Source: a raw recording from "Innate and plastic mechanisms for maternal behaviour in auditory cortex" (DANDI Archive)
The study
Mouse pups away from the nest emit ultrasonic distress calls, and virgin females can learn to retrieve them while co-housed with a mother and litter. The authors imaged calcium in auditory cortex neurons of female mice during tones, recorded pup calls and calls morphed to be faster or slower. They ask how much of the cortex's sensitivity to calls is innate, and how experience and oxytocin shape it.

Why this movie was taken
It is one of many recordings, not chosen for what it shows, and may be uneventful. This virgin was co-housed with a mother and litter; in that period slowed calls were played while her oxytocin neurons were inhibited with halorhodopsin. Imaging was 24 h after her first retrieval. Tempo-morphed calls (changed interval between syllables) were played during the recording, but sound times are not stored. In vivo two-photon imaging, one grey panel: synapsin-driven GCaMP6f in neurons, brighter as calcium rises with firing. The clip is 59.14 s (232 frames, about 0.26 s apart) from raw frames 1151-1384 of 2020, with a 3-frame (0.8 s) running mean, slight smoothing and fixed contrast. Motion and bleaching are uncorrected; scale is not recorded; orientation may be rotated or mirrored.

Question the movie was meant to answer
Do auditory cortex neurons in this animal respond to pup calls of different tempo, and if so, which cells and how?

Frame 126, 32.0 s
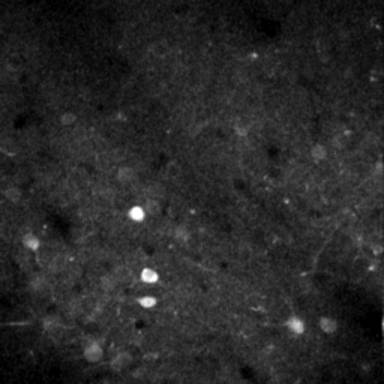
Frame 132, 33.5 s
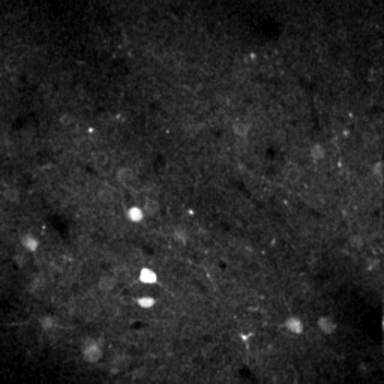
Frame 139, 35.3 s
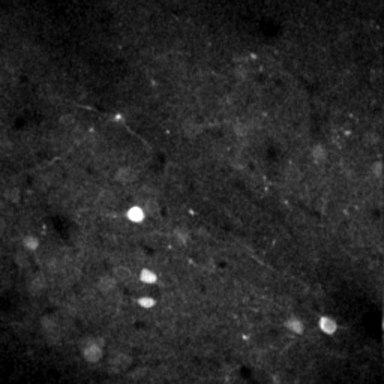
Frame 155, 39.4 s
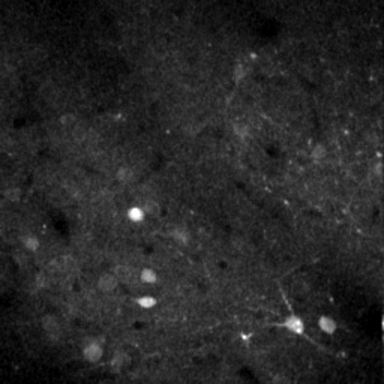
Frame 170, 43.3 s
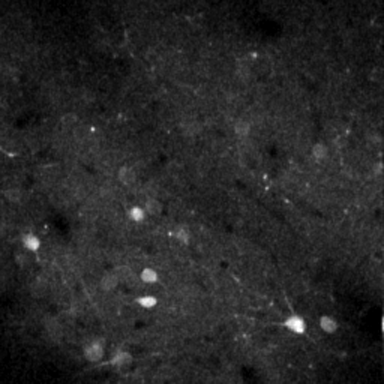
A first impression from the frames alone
Two distant structures light together in the same configuration 22 s apart. Seen: at 30.2 s the lower-left neighbour and its long forked dendrites are lit while the twisted process near the multipolar cell is visible with a bright punctum below its end. At 52.2 s the same combination returns, including the punctum in the same place. Around 40-44 s the neighbour is active without that punctum. Inference: a repeating small ensemble, or a distant axon or dendrite of the same neuron. A shared return to the same slightly different depth is the main alternative.

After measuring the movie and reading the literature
Two structures flash together twice, link unproven
A branching nerve cell and a distant bright fibre lit up together twice in one minute, but each mostly lit without the other there and in a second recording of the same spot, so they are probably not one cell, and whether they share a weak common input or merely coincided cannot be told.

What could not be tested comes first: sound times are not stored, no z-stack exists, and the fibre cannot be traced. Cause, depth and cell identity are therefore inferred.

A lower-left neuron lights its forked dendrite, basal process and soma while, about 150-180 pixels away, a round swelling and a short beaded segment light near the multipolar cell. This is seen twice, at fork peaks 117 and 206 and punctum peaks 119 and 205, with the punctum in one place. The 'same configuration' is narrower than reported: the left part of the twisted process has its own history and is dark in the second episode. Segment and punctum do belong together in both recordings (r 0.65-0.83), perhaps one axon (inference).

The neuron and that fibre are not one unit. In the main movie 2 of 4 fork events and 2 of 3 punctum events pair. At frame 10 the punctum is at its brightest while the fork is silent; at 157 and 174 the fork fires without the punctum. The order reverses, although the second lag is below one frame. Whole-clip r is 0.25, against 0.78-0.83 for parts of the neuron.

rec_15981221 shows the same field of the same mouse. The controls repeat (0.80 and 0.81), but fork and punctum do not (-0.07). One pair there, 24 and 28, is a near miss. Over both movies 2 of 7 fork events pair within 2 frames (p = 0.067) and 3 of 7 within 4 frames (p = 0.03).

I first called this chance. An all-pairs test went against that: 41 of 3114 distant pairs of active spots repeat a coincidence where shifted data give 11.6, and the excess survives removing high-shift frames (25 against 7.2). Some shared drive is therefore present in this one minute. It hardly carries over to the companion movie: far-pair correlations replicate at 0.06, near pairs at 0.60. Whether this particular pair takes part cannot be told. Fork and right segment also correlate in the main movie (0.19-0.40 depending on ROI), and not in the second.

A matched depth is not favoured by background texture, but true depth was not measured. The running mean makes near coincidences look simultaneous, and the clip is 234 of 2020 raw frames.

The nearest opened paper, PMC8376248, already describes recurring cortical coactivity; PMC12121936 gives the 0.8 criterion this pair fails. The source paper was not accessible. Coincidence and weak common drive remain close; one cell is unlikely. Interest is low.

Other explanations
1. Weak common drive (calls, arousal, or loose ensemble), about 40%. For: the excess of repeated distant pairs above, and the loose third match at 24/28. Against: of 2220 far pairs with r at least 0.25 in the main movie, mean r in the second is 0.025 (0.005 for all far pairs); replication correlation is 0.06 for far pairs and 0.60 for near pairs; fork-punctum does not replicate. Population periodicity reached but did not exceed the 95% null limit (0.157 and 0.157). Stimulus locking cannot be tested.

2. Same neuron (distant axon or dendrite), about 4%. Against: punctum fires with fork z -1.4, -0.6 and -0.7 at frame 10 and at 114 and 216 of the second movie; 2 strong fork events in each movie have no punctum (z at most 1.3). Branch failure or depth shifts cannot be strictly excluded.

3. Shared depth or position, about 6%. Against: similarity of inactive texture between episodes is 0.702, against medians 0.699 and 0.690 (65th and 77th percentile); texture components differ (-0.6 against +1.0). These are indirect; true axial position was not measured, and ordinary coactivity could be modulated by small depth changes.

4. Duplicated or spliced frames: excluded. The 3-frame running mean widens events by 0.8 s and so makes near coincidences look simultaneous; it cannot create a punctum or couple distant pixels. The excerpt is 234 of 2020 raw frames, so both episodes come from a minute that may not be typical.

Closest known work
PMC8376248 (opened, passages): nearest. Recurring coactive groups of cortical neurons, tested against circular-shift surrogates, in visual cortex somata over weeks. Same: repeated coactivity and the null. Different: here one pair, one minute, neurites, not replicated. Nothing is left as new.

PMC12121936 (opened, passages): distant segments of one axon or dendrite can appear disconnected; candidates for grouping need correlation near 0.8, with z-motion screening. Our same-cell pairs reach about 0.8; the claimed pair does not.

PMC8387235 (opened, passages): same co-housing model, PVN and oxytocin recordings; nothing on this in the passages read.

PMC12685297, PMC6664352, PMC7318612 (not opened; abstracts only): variable auditory ensembles, reading neurite calcium signals, z-motion correction.

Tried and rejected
Circular-shift correlation, coincidence counts at 2, 3 and 4 frames, lagged correlation, and moving the punctum ROI by up to 2 px (main r 0.12-0.25, second -0.10 to -0.05). Search for other spots active in both episodes: 4 of 264, of which three are parts of the fork neuron and one the punctum, so no wider recurring group at those two times (1.2 expected). Texture index for a matched plane: none found. Population periodicity as a stand-in for sounds: not above null. My first conclusion, chance at about 80%, was lowered after the all-pairs test. My earlier statement that 5 of 6 opportunities lacked a partner was a wrong count and is replaced. So is the statement that the two never lit together in the second movie.

